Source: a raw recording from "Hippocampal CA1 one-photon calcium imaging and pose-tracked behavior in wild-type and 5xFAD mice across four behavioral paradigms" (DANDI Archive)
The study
An open collection of 201 sessions from 47 mice in open-field and contextual fear tasks, made for asking how CA1 cells represent place, movement, objects and context across days, genotypes and treatments.

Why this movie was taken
It is one of many recordings, not chosen for what it shows. A wild-type male, 8 months old, moves freely in a 44 x 44 cm arena with four fixed objects, day 3 of 4. A head-mounted miniscope images dorsal CA1 through a GRIN lens; virally expressed GCaMP6s brightens as calcium rises in active neurons. Left: fluorescence, fixed contrast. Right: local rise above each pixel's 30th percentile, diffuse background removed, black 0 to white +75.6%; field-wide changes show only on the left. The 59.52 s clip starts 404 s into the session; 169 frames, about 0.35 s apart, each averaging 7 raw frames, so faster changes are blurred. Pixels 2.53 µm. Rigid motion correction was applied; bleaching was not corrected. Compression leaves blocky texture. The mouse itself is not shown. Scored behaviour: object 1 at 16.0-17.9 s, object 2 at 55.0-57.0 s; seven rearing bouts between 20.8 and 51.0 s; mean speed 0-5 cm/s.

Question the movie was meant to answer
Which spots in the field change in brightness, when, and do any changes coincide with movement, rearing, location or object visits?

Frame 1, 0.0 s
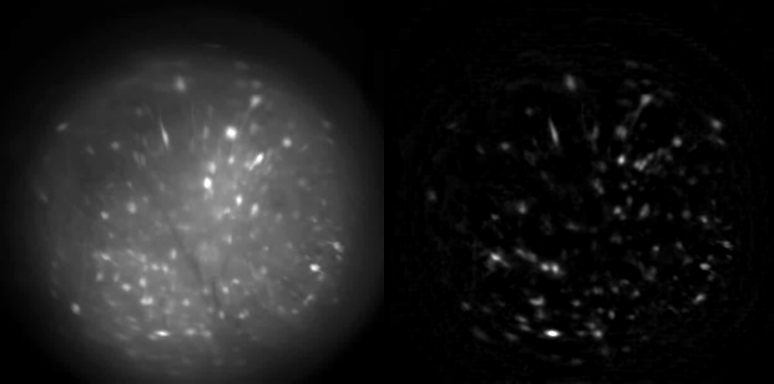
The CA1 neurons seen through the lens, probably mostly pyramidal cells although the CAG promoter does not select for them, fire in sparse, changing subsets, and GCaMP6s reports this as calcium enters through voltage-gated channels during spikes, especially bursts. The sensor rises over a few hundred milliseconds and fades over seconds; after viral delivery in mouse cortex its half-decay averaged about 1.8 s during behaviour [PMC4177405]. Each glow therefore summarises recent firing rather than single spikes. In other work, many CA1 cells fire at particular places, and some also depend on speed, objects or context, driven by CA3 and entorhinal input and restrained by local interneurons. This recording asks whether such cells switch on as a wild-type mouse moves, rears and visits objects in an arena it has met on earlier days.

At the start, a scattered minority of cells is already above its own low baseline. One near the lower edge of the field is strongest, and a neighbouring pair and several dimmer somata are also raised, probably still carrying calcium from spikes before the clip. Some cells bright in raw fluorescence, including a prominent one in the upper field, are weak in the local-rise view, so high resting signal or indicator expression may explain them better than current firing. Dark branching lines are probably blood vessels, and the diffuse haze is probably neuropil and out-of-focus cells. No object visit or rearing is scored now, so this activity has no assigned behavioural cause.

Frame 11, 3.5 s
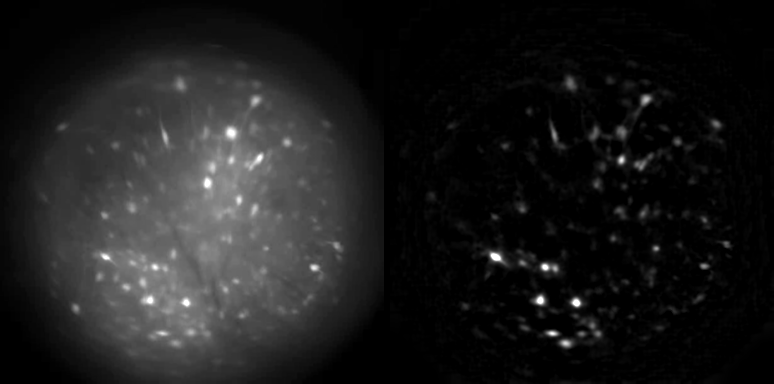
A new subset of CA1 cells is recruited in the lower field while an earlier active cell winds down. One soma climbs between about 1.1 and 1.8 s and stays high. Then three cells start within a frame or two of each other near 2.5 s: a neighbouring soma, the elongated cell farther to the side, which was already partly raised, and another near the lower edge. All three are still rising at 3.5 s. Rises sustained over a second probably reflect repeated spikes or bursts, with GCaMP6s summing their calcium. The cell that was strongest at the start dims gradually over the same seconds, as expected if its firing has slowed or stopped and calcium is being pumped out. One member of the neighbouring pair strengthens by 1.1 s and holds, so it probably kept firing rather than only carrying old calcium.

The near-simultaneous trio could share an input. A shared motion or focus artefact is less likely, because other sources stay level or dim at the same moment. The mouse has just moved from the wall into a corner at 2.7 s at about 2 cm/s, so place could contribute, but no object visit or rearing is scored here and the trigger is unknown.

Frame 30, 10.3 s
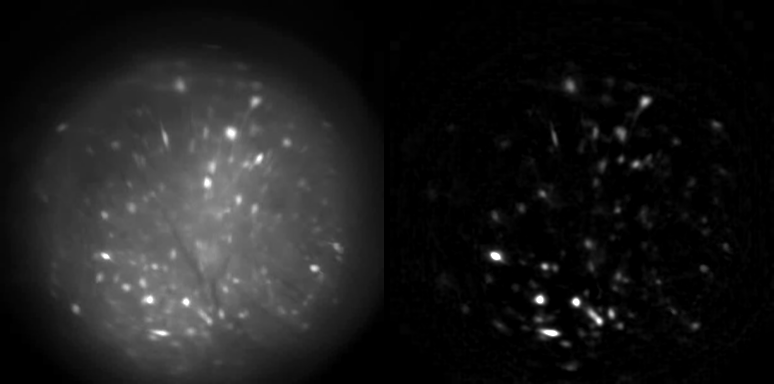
CA1 activity shifts again as one earlier cell fires anew and another source joins. The flat, elongated cell near the lower edge is the one that was strongest at the start: after fading, it climbs again in two steps between 3.5 and 5.3 s, then slowly dims, so it has probably fired fresh bursts. Beside the dark vessel, another source rises from about 5.7 s, pauses from 6.4 to 7.1 s and steps up again by 7.8 s, as two bursts would do. From 8.9 to 9.6 s its signal stretches as a rod toward the neighbouring soma, and at 10.3 s it is fading while a small spot appears beside it. Calcium in a proximal dendrite could explain the rod, but a back-propagating spike crosses such a distance in milliseconds, so the late, second-long spread more likely reflects a second, overlapping cell or accumulating calcium. The vessel also looks sharper at 10.3 s, so a slight focus shift may contribute.

The three previously strong somata remain high for several seconds. The one at the side sags and then recovers near 8 s, which supports repeated firing; all three are near the display ceiling, so smaller changes would be hidden. The neighbouring pair wanes, as do several upper cells. With no scored rearing or object visit, ongoing location or internal state is only a guess.

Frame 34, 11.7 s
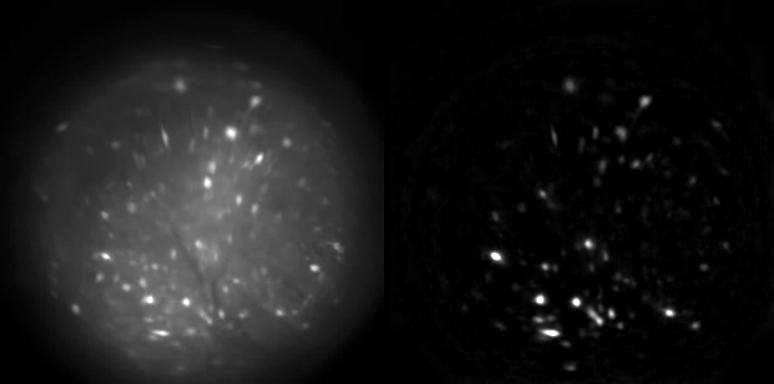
Three more CA1 cells join the active set within about a second, around the forked vessel. The soma beside the vessel's stem, only a small spot at 10.3 s, is strong by 10.6 s and makes the largest of the three rises in raw fluorescence. The cell just above the fork is faint at 10.3 s, climbs clearly by 10.6 to 11.0 s and then holds. The third, in the lower field beyond the vessel, appears at 11.0 s and is bright by 11.3 s. Rises over two or three frames fit a short burst or run of spikes, with the slow fall of GCaMP6s helping to hold the plateau. Because most neighbours stay steady, a focus shift is an unlikely cause.

Most earlier recruits remain raised, so the ensemble is growing rather than being replaced. The flat cell near the lower edge dims slightly, and the rod fades but remains visible, as expected for slow calcium clearance.

Object 1 is not scored until 16.0 s. The mouse has been in a corner since 8.7 s, moving at only about 1 cm/s, so a large change of place is unlikely to drive these onsets. Head turning or an internal sequence remains possible.

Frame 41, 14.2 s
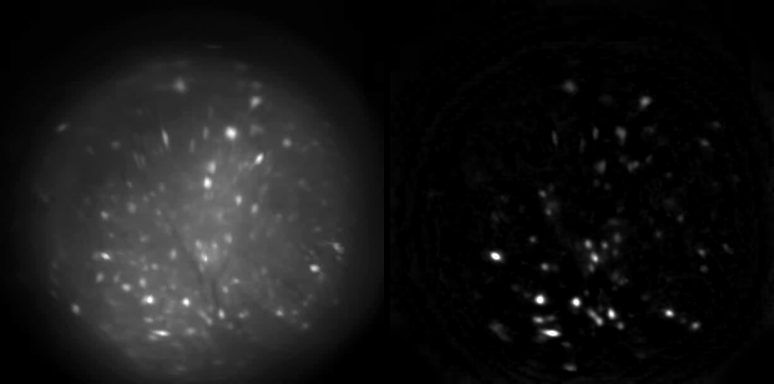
The active CA1 ensemble now turns over near the forked vessel: the two cells that came on near 11 s lose calcium as two other cells gain it. The cell just above the fork fades steadily from 11.7 s and is weak by 13.5 s, and the cell in the lower field beyond the vessel dims more slowly. Both declines fit brief firing followed by slow calcium clearance. The soma beside the vessel stem, already active since 10.3 s, fires again: it climbs from 12.0 to 12.8 s and then sags. Between the fork's arms, a separate cell appears at 13.8 s and is bright by 14.2 s, while its neighbour stays dim.

The long-active ensemble is starting to run down. The soma nearest the lower edge's centre still holds, but the elongated one at the side and the flat cell have lost calcium steadily in raw fluorescence for several seconds, a fall the clipped local-rise view largely hides. A diffuse patch near the lower edge strengthens, perhaps an out-of-focus cell or neuropil.

The field-wide haze also falls by roughly a fifth between about 9 and 14 s, while the mouse stays in a corner at about 1 cm/s. Pooled neuropil activity that declines with inactivity could explain this, though blood flow could too. Because the mouse has not left the corner, an approach to object 1 is unlikely to drive the turnover.

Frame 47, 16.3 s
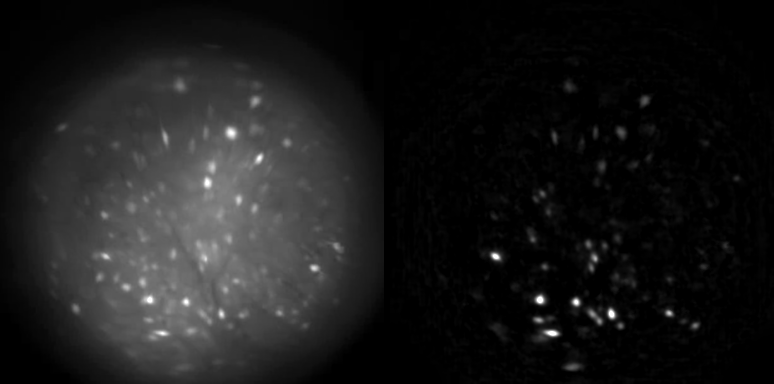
The CA1 field brightens as a whole as the mouse leaves its corner, and one cell, the soma beside the vessel stem, probably fires again as object investigation begins. The haze reaches its low at 15.2 s and rises about a fifth by 16.3 s, as the mouse moves out along the wall and mean speed goes from about 1 to 3 cm/s. Pooled neuropil activity rising with movement or arousal could explain this; blood flow could contribute.

The stem soma has lost about a third of its calcium signal since 12.8 s. It turns upward at 15.9 s and jumps by 16.3 s, around the start of the object 1 bout at 16.0 s. Its nearest bright neighbours hold steady or fall, which favours a new burst over a focus shift. Because this cell had already burst at about 10.3 and 12.4 s, far from any scored visit, and movement begins at the same moment, it cannot be called object-responsive.

Between the fork's arms, the recent recruit loses calcium slowly. A source at the lower edge strengthens and widens by 15.9 to 16.3 s, perhaps an out-of-focus cell, while the diffuse patch near it weakens. The long-active somata persist but are fading, so most of the ensemble carries over into the visit.

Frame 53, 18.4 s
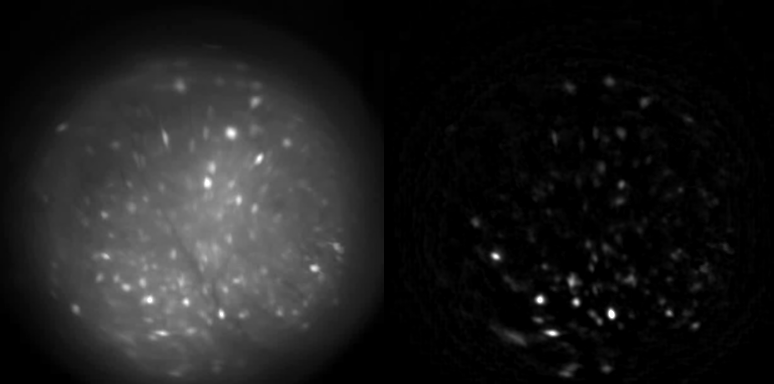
During the object 1 visit, CA1 adds two modest sources while most of the strong cells persist. A broad source above a long-active soma, on the near side of the vessel, appears at 17.0 s, is clear by 17.4 to 17.7 s and then eases. Its blurred shape suggests a deeper cell or several overlapping cells. A small cell in the mid-field also rises at 17.0 s, holds through 18.1 s and then dims, probably after a brief burst. Both start inside the bout (16.0 to 17.9 s), but one visit cannot separate object coding from place or speed.

The cell beside the vessel stem stays high, whereas the long-active soma below the broad source and the rod lose calcium, consistent with reduced firing.

Curved bands strengthen at the lower margin from 17.0 s as the lower-edge source weakens and shifts. That pattern fits a focus shift or local tissue movement better than spiking, so my earlier out-of-focus-cell reading there is less secure.

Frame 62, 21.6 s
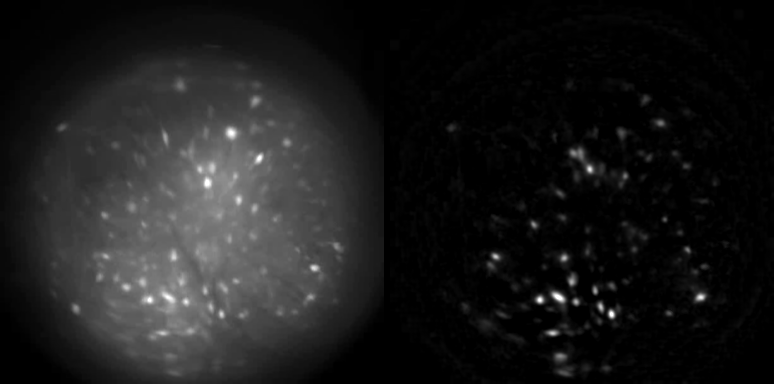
CA1 recruits new cells in two waves, one after the object 1 visit and another around the first rearing bout. By 19.1 to 19.5 s, two cells along the vessel gain calcium beside the persistently active stem cell. A small cell across the vessel also rises, then fades by 21.3 s, suggesting a brief burst. The broad source strengthens again after the visit ends, so I was wrong to suggest it was only easing; its activity is not confined to object investigation.

By 20.5 s, two cells in the mid-field and one toward the far side are active, before rearing starts at 20.8 s. Between 20.5 and 21.3 s, a tight upper-field cluster appears, as does an elongated cell between two long-active somata, which brightens further by 21.6 s. Rearing might drive these later onsets, but head movement could shift focus: the vessel sharpens and streaks grow at the lower margin. The flat cell loses calcium, consistent with slower firing.

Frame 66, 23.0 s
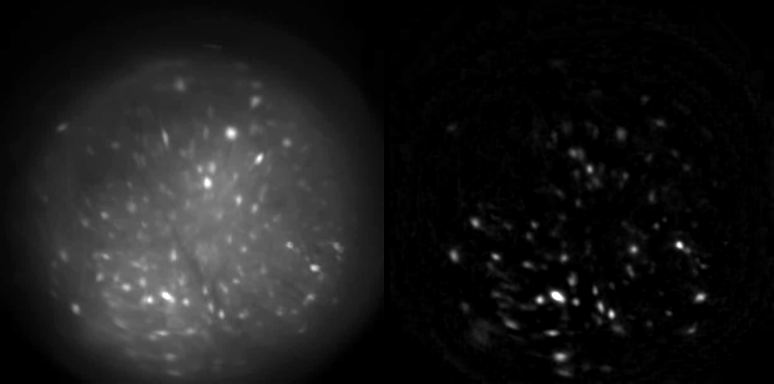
CA1 keeps swapping members in the gap between the first two rearing bouts (20.8-21.5 s and 23.2-25.0 s), with newly active cells appearing on both sides of the vessel while the upper-field cluster loses calcium. The elongated cell between two long-active somata brightens steeply until about 22.3 s, then stays one of the strongest sources, so it probably kept firing after its first burst. Across the vessel, a mid-field soma climbs from 22.0 to 22.7 s. Farther toward that margin, another cell is faint at 22.7 s and jumps by 23.0 s in both views, which suggests a strong burst.

On the opposite margin, one cell rises by 22.3 s and a second strengthens through 23.0 s. Streaks also grow nearby, so tissue movement could contribute there. The upper cluster's gradual fade fits slow calcium clearance after brief firing. Most of these onsets come after the first bout has ended; only the jump at 23.0 s falls just before the second is scored. The mouse stays by the wall throughout, so head direction, posture or small changes of place might recruit different cells, but that is a guess.

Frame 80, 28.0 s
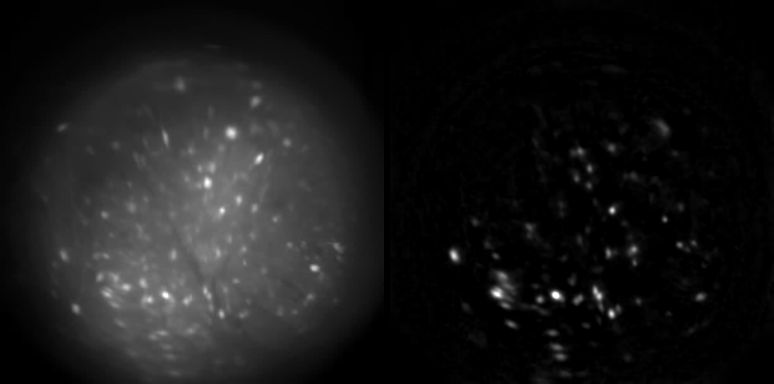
CA1 recruits cells in two clusters, one near the start of the second rearing bout (23.2-25.0 s) and another just before the third (26.8-28.0 s). A soma near the long-active group begins rising at 23.0 to 23.4 s, is among the brightest cells by 24.8 s and dims only slowly. The marginal cell seen strengthening earlier also climbs to 24.8 s and stays high, suggesting repeated spikes. The upper-field cluster regains calcium from 23.4 to 25.5 s before waning, so the fade I reported was not the end of its activity.

Across the vessel, an elongated cell peaks near 25.5 s then fades, as after a brief burst. Between 25.9 and 26.9 s a mid-field soma farther up, a blurrier source beside the lower-field soma, and several cells along the vessel stem all rise. The blurrier source is probably a second cell rather than spread of calcium from the first. Among the vessel cells, the stem soma that jumped at object 1 fires again at 26.6 s, with no object visit scored.

The second cluster comes shortly after the mouse enters the centre zone at 25.3 s and precedes the scored bout by up to a second. Preparation for rearing, the new location, or imprecise bout scoring could each explain it. The vessels sharpen and lower-margin bands change by 28.0 s, so focus may add to the weaker signals.

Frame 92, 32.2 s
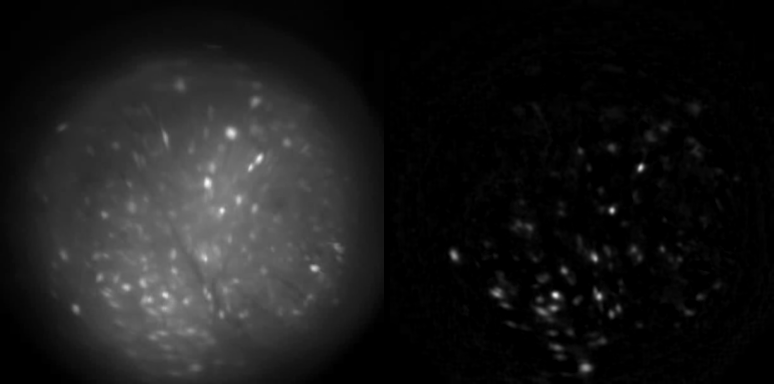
CA1 lets one active group run down while recruiting replacements at separate sites, some of them around the fourth rearing bout (30.9-31.8 s). The lower-field soma that burst near 24 s, its blurrier neighbour and the cell at the vessel's base lose calcium gradually from 28.0 s. The long-active soma between them and the vessel also falls, by about a third in raw fluorescence between 28.0 and 32.2 s without a clear new rise. All these declines fit slower firing followed by calcium clearance; the last stays bright only because it started from so high a level.

Between 30.1 and 31.2 s, a soma above that cell and a distant upper-field cell switch on. The first fades slowly to 32.2 s, as after a brief burst, whereas the second strengthens to 31.2 s and then eases. The mid-field soma that rose before the previous bout sags until about 30.5 s and rises again by 31.2 s, suggesting renewed firing. At 32.2 s, after the bout, the cell between the fork's arms that fired near 14 s jumps, as do sources just below the long-active soma.

A source at the lower margin grows from 29.4 s, but earlier movement there makes spiking less certain. Three onsets start within about half a second of the bout's start, but the mouse also leaves the centre zone for the wall at 31.2 s, so rearing and place cannot be separated here.

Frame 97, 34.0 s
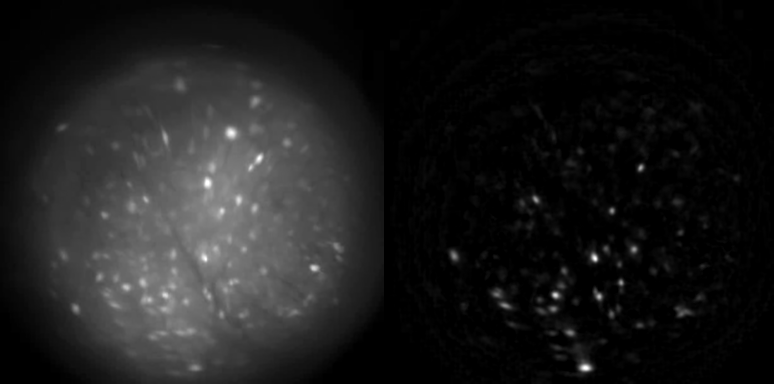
One burst in CA1 proves sustained while cells that had been active elsewhere wind down. The cell between the vessel fork's arms, which had just jumped at 32.2 s, climbs further to about 33 s and then dims only slightly, so it probably fired repeatedly rather than once. Its rise starts after the fourth rearing bout ended (31.8 s) and before the fifth began (33.1 s). Over the same seconds the mid-field soma and the distant upper-field cell lose calcium steadily, which suggests that the mid-field cell's renewed firing was short-lived. The sources just below the long-active soma also weaken by 34.0 s, whereas the soma itself stays raised but dimmer.

On the opposite side of the vessel from the mid-field soma, a compact cell rises at 33.3 to 33.7 s and is clear in both views, consistent with a fresh burst. A cell beyond the fork rises in step with it. Both start within about half a second of the fifth bout (33.1-34.5 s), so rearing may contribute, though one coincidence is weak evidence.

The lower-margin source keeps brightening, but fine streaks also sharpen in the upper field, so focus or tissue movement remains possible there.

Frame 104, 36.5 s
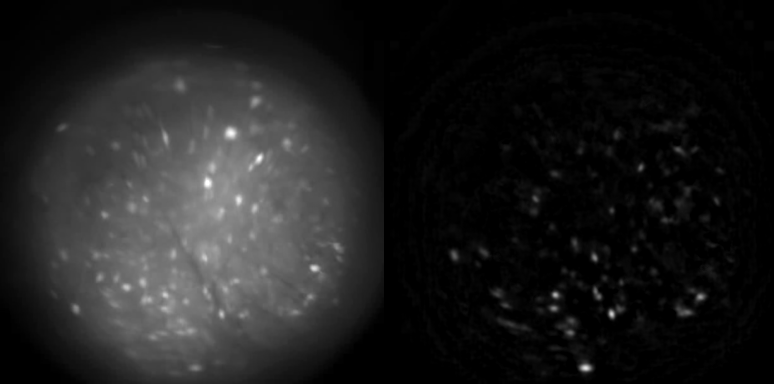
CA1 hands activity to new cells while the bursts seen near 33 to 34 s run down, and the field-wide haze rises as the mouse speeds up. The cell near the vessel fork loses calcium gradually to 36.5 s, so its sustained firing has probably slowed. The compact cell that appeared at 33.7 s dims from 34.4 s, consistent with a short burst.

By 34.7 s, just after the fifth rearing bout ends (34.5 s), two blurrier sources have risen between those cells, along with one across the vessel and one near the side margin. The source across the vessel soon fades into diffuse signal, whereas a cell toward the far lower margin rises by 34.7 s and fades only slowly. From about 35.4 s the stem soma that burst near 10, 12, 16 and 27 s fires again, reaching one of the strongest rises at 36.1 s in both views. It has now burst in a corner, along the wall and in the centre zone, so neither object 1 nor one fixed zone explains it.

The haze grows by about 7% from 34.0 to 36.5 s as mean speed increases to between 3 and 5 cm/s, which fits more neuropil activity during movement, although blood flow or focus could also contribute. Hazy upper-field patches are therefore weak evidence for single cells. No rearing is scored after 34.5 s, so the later onsets need another cause.

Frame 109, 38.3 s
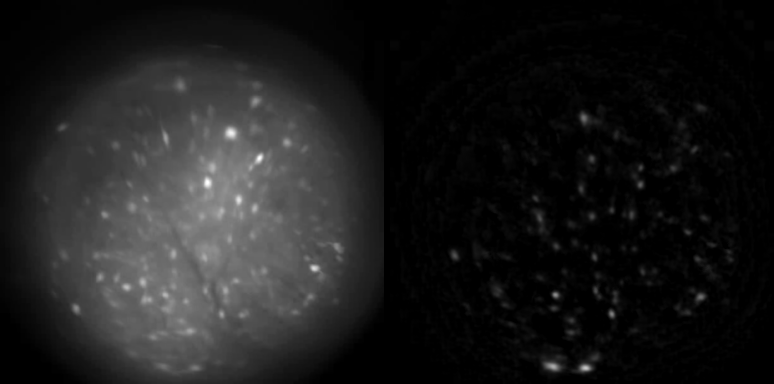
CA1 keeps little of its recent lower-field activity and gains scattered new signals farther up. The stem soma loses calcium steadily from 36.8 s, as do the cell near the fork and one of the two cells at the side margin. These declines fit slowing firing and gradual calcium clearance. The hazy upper-field patch is largely gone by about 37.6 s.

A small cell in the mid-upper field appears at 37.6 s just below one already raised and stays visible. Another upper source is faint at 37.6 to 37.9 s and distinct by 38.3 s, perhaps a fresh burst, though too recent to judge.

At the lower margin, a second source emerges beside the persistent one from about 37.2 s and strengthens to 38.3 s. It could be a firing cell, but the fork's second arm becomes clearer over the same seconds, so a focus or tissue shift may explain this source and many of the small upper signals.

The raw haze peaks near 37.2 s and has dropped by about 8% at 38.3 s. The mouse is at its fastest in the clip here, averaging 5 cm/s from 36 to 38 s, then slows. No rearing is scored, so this turnover belongs to walking through the centre zone and back to the wall.

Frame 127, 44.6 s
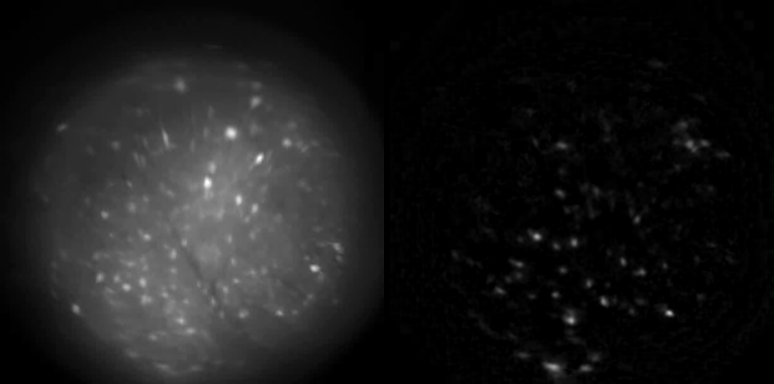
CA1 runs a series of stronger bursts across the mid and lower field, densest around the sixth rearing bout (40.4-41.1 s). Two mid-field cells gain calcium by 39.3 s; one fades by 41.5 s, while the other declines and then rises again at 41.8 s, suggesting renewed firing. A cell off the upper end of the vessel climbs from 39.7 to 40.7 s, in raw fluorescence too. A cell across the vessel follows at 40.4 to 40.7 s, and one beside the stem near the fork at 40.7 to 41.5 s. So rises straddle the bout, beginning before it is scored.

From 41.5 to 42.2 s, after the bout, the cell in the lower field beyond the vessel that fired near 11 s becomes active again after a long silence. The mouse was in a corner both times, so place tuning is possible, although which corner is not known. Each of these cells later dims over seconds, as expected when firing slows and calcium is cleared. Another lower-field source rises from 43.2 to 43.9 s and then eases.

The upper source that was too recent to judge at 38.3 s holds to about 40.4 s, then fades, consistent with a real burst. The lower-margin pair loses its compact shape by 44.6 s, so tissue movement remains plausible there. The brief bout also falls within a stay in a corner, so posture and place are confounded.

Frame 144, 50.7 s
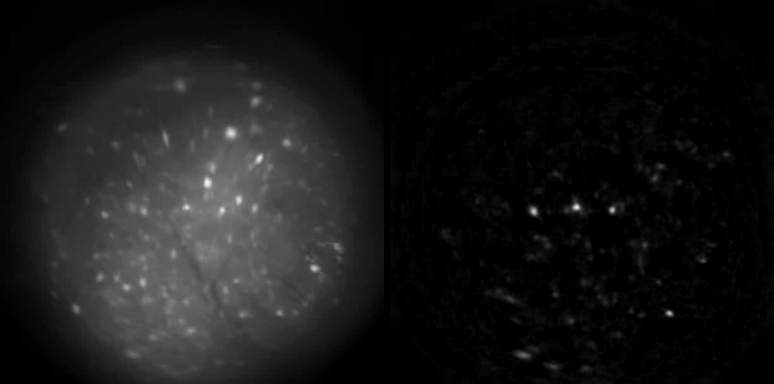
CA1 lets its scattered lower-field activity run down and concentrates its strongest signals in three separate mid-field cells, which switch on in turn around the seventh rearing bout (49.0-51.0 s). Most lower cells, and the cluster toward the upper side margin, lose calcium gradually to 48.5-49.6 s, as firing slows. A cell above the vessel that lit up by 45.7 s also fades over several seconds.

The first of the three starts at 48.5 s, half a second before the bout, and is near its peak by 49.2 s. The second starts at 48.9 s and steps up again at 50.7 s. It is the mid-field soma that also rose close to the bouts at 26.8 and 30.9 s, in the centre zone then and in a corner now, so a link to rearing is worth testing. The third lies beside the fading cell, starts at 50.3 s while the bout is still scored and is bright by 50.7 s, suggesting a fresh burst in a neighbour. The latter two also stand out in raw fluorescence.

The far lower-margin cell dims to 48.9 s, then rebrightens at 49.2 s, so it probably fired again. The mouse has been in a corner since 42.8 s, as when this cell fired before.

Raw haze swells slightly to 49.2 s and then falls as the mouse stays almost stationary, and the lower-margin source shifts, so focus may affect weaker signals.

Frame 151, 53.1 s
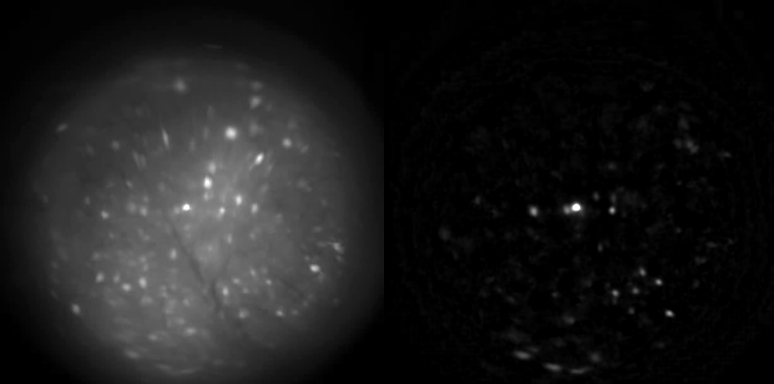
CA1 drives one mid-field cell into its strongest burst while a small group of lower cells begins to join it. The middle of the three mid-field cells, just off the vessel's upper end, began its rise at about 50.3 s, in the last second of the rearing bout scored to 51.0 s. It climbs to a peak near 51.7 s and declines only slightly by 53.1 s. Calcium that builds over more than a second and then stays high probably reflects repeated spikes. Its two companions do not follow: the one across the vessel dims steadily from about 51.7 s, as firing slows, and the other weakens only slightly. This separation argues against shared input or focus as the main cause.

Beyond the vessel fork, two cells rise by 52.1 s and are clear by 52.4 s, and further small sources appear near them by 53.1 s, while the far lower-margin cell stays raised. The fork's second arm and the curved bands at the lower margin sharpen at the same time, so focus may add to these weaker signals.

Rearing could have started the strong cell's burst, but its plateau outlasts the bout by two seconds. The fork group comes on after rearing and before object 2 at 55.0 s, as the haze recovers from a low at 51.4 s and the mouse leaves its corner at 52.8 s.

